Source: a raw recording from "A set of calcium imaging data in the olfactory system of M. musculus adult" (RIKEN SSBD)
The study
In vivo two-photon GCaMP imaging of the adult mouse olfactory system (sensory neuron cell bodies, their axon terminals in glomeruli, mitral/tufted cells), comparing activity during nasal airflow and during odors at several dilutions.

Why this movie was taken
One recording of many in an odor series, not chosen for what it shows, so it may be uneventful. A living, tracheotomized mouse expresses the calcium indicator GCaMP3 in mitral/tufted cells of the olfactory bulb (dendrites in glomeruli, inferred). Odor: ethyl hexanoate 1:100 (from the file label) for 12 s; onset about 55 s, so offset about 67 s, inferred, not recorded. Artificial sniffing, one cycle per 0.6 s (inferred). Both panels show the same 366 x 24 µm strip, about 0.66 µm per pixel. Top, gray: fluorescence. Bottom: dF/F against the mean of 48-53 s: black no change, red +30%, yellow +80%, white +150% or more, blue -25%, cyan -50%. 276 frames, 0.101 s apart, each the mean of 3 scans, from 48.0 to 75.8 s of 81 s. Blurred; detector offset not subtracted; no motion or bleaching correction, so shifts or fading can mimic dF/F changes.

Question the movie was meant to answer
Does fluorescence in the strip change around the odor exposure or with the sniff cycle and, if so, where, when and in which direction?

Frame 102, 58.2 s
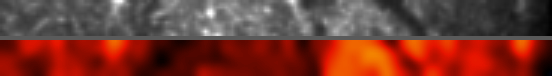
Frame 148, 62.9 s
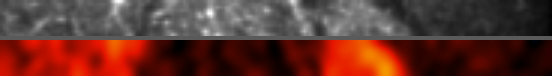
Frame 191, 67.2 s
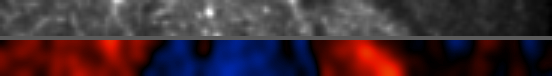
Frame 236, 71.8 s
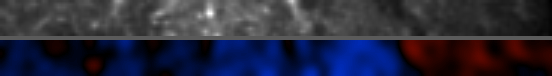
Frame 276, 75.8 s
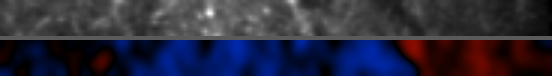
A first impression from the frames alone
Mitral/tufted dendrites brighten after the odor drive ends elsewhere and stay active about 2 s longer. Seen: the neighbour is at about 15-20% at 67.0-67.2 s, nearly 40% at 67.8 s and still bright at 68.6 s. It fades by 69.4-69.8 s. Dendrites across the dark gap are already at baseline by 67.5-67.8 s. Per the notes, three other recordings of this strip repeat the sequence. Known: GCaMP3 decay is a fraction of a second, so lingering indicator signal alone does not explain 2 s, and some glomeruli have slow glutamate offsets. Inference: the rise at offset is harder to explain by slow odorant clearance alone. It suggests release from inhibition, or sensory neurons that recover from block or adaptation as concentration falls. An off-type component on top of an on response in one glomerulus could mark odor end.

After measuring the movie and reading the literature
One smell-map unit stays active after odor ends
In four of four repeats of one odor trial in one mouse, a small unit of the olfactory bulb stayed active for about two to three seconds after its neighbors had switched off, and on average became slightly more active, a mix of odor-on and odor-off response already described in bulb output cells.

What could not be tested comes first: odor concentration at the nose, sensory axon activity, other durations and other dilutions. The cause of the finding is therefore open.

Four territories answer ethyl hexanoate differently. A (left) follows each artificial sniff and stops with the odor. D (right of the dark band) bursts and collapses to near baseline while odor continues. B keeps its airflow rhythm. C, the neighbor in the finding, starts 0.4-0.9 s later than A and D, builds up and stays high.

The core holds in 4 of 4 movies. After the last pulse A falls below 10% in about half a second, while C takes 2.5-3.1 s. The indicator cannot explain it, because A decays with a constant of 0.24-0.38 s. Motion, focus and saturation show nothing matching. These are repeats of one strip in one animal, so one territory is counted.

The brightening is weaker than described. The low value at 67.0-67.2 s is a sniff trough. Averaged over sniffs, the main movie goes from 0.41 to 0.47, within its own range of pseudo-offsets; the other three exceed theirs. Over six windows the excess appears in 6, 3, 4 and 6 of 6 for _1, main, _3 and _4, and in 6 of 6 for the pooled trials. Some raw steps are negative, and the lower left of C does not rise in two of four. A modest rise is supported by the set, not by this movie alone.

The first reader did not note that C runs nearly opposite to A during odor, 133-174 degrees apart in 4 of 4. Gap, band and oblique process do not invert. The rhythm tops all 20 other frequencies in three of four trials. I infer that something suppresses C at each odor inhalation and that its removal adds to activity outlasting the odor. It could be bulbar inhibition or sensory neurons failing at peak concentration; half-cycle-delayed excitation would look alike. Against simple release, an antiphase ripple persists after odor in three of four. Residual odorant is not excluded, though C's late onset argues mildly against it.

The response type is in print. Two-photon imaging of mitral/tufted glomeruli found on plus off responses in 28 of 500 measurements, with no such complex dynamics in sensory input. Persistent OFF activity, with release from inhibition proposed, and slow glutamate offsets are also reported. The source paper was not found; the Fig5-S5 label means it may plot these traces.

Verdict: a repeatable new case of a known kind. What is left as new is only the antiphase link, in one territory.

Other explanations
1. Residual odorant, with sensory neurons of C recovering from block or desensitization as concentration falls (0.3). For: strong dose (1:100), delayed build-up, antiphase dips, ripple continuing after odor in 3 of 4. Against: C starts later than A and D in 4/4, whereas a very sensitive glomerulus should start early; A and D stop within about one cycle. Not excluded.

2. Slow local excitation (prolonged glutamate, external tufted or mGluR drive) with no true off event (0.25). For: prolonged glutamate after odor offset and tonic responses are published; the rise is weak in main. Against: the pooled step exceeds every pseudo-offset in 6/6 windows. It may explain the persistence with release adding the small rise.

3. Slow GCaMP3 decay (under 0.03). Against: A decays with 0.24-0.38 s in the same frames, and decay cannot give a rise.

4. Motion, focus, bleaching or saturation (under 0.03). Against: no displacement step, focus index steady, no saturation, neighbors step down.

5. Change in sniffing at offset (under 0.05). Against: artificial cycle; B keeps its rhythm through offset.

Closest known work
Nearest: PMC8474650 (opened in passages). Two-photon imaging of mitral/tufted output glomeruli in mouse: 28/500 glomerular measurements show both an on and an off response, 2/500 an off response alone; such complex dynamics were not seen in the input. Same: compartment, mixed on/off in single glomeruli. Differs, and left as new: the passages read do not mention sniff-antiphase modulation in the same glomerulus.

PMC13066794 (opened in passages). Awake mouse mitral/tufted glomerular dendrites: OFF responses anticorrelated with ON, persisting for seconds, attributed tentatively to release from inhibition. Differs: population level, largely exclusive ON and OFF sets, GCaMP6f, awake mice.

PMC8059884 (opened in passages). Glutamate onto mitral/tufted dendrites: prolonged increases returning slowly after odor offset, slow facilitating and tonic responses; finds little evidence for lateral inhibition as a cause of suppression. Differs: glutamate; no offset rise in the passages read.

PMC3578271 (opened in passages). OFF responses in juxtaglomerular neurons whose latency follows odor duration. Differs: interneuron cell bodies.

PMC6397952 (opened in passages). Mitral/tufted cells selective for concentration decrements. Differs: spikes, concentration steps.

PMC3610170 (opened in passages). Apparent offset responses in awake mice can come from sniff bursts. Differs: sniffing here is artificial.

PMC8578712 and PMC7335155 (opened in passages) gave no closer match.

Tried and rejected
Rigid motion correction left the effects in place. The first one-cycle rise test was ambiguous (main -0.03, _3 0.00); the two-cycle window of a check was chosen after seeing the data, so a check repeats the test in six windows and reports all of them. The reader's near doubling from 67.0 to 67.8 s is rejected as the size of the effect because it starts from a sniff trough. Tested and dropped: slow indicator, saturation, focus, duplicated frames, spill from gap, band or process. C and D correlate at -0.90 to -0.95 after odor, but any two opposite slow trends would, so no coupling is claimed. Processing: averaging three scans, blur and the 48-53 s baseline act alike on all territories and cannot create a 2-3 s persistence or an inversion confined to C; the unknown black level can change amplitudes, not sign or timing. The excerpt ends at 75.8 s, so the late under- and overshoot are not followed to recovery.

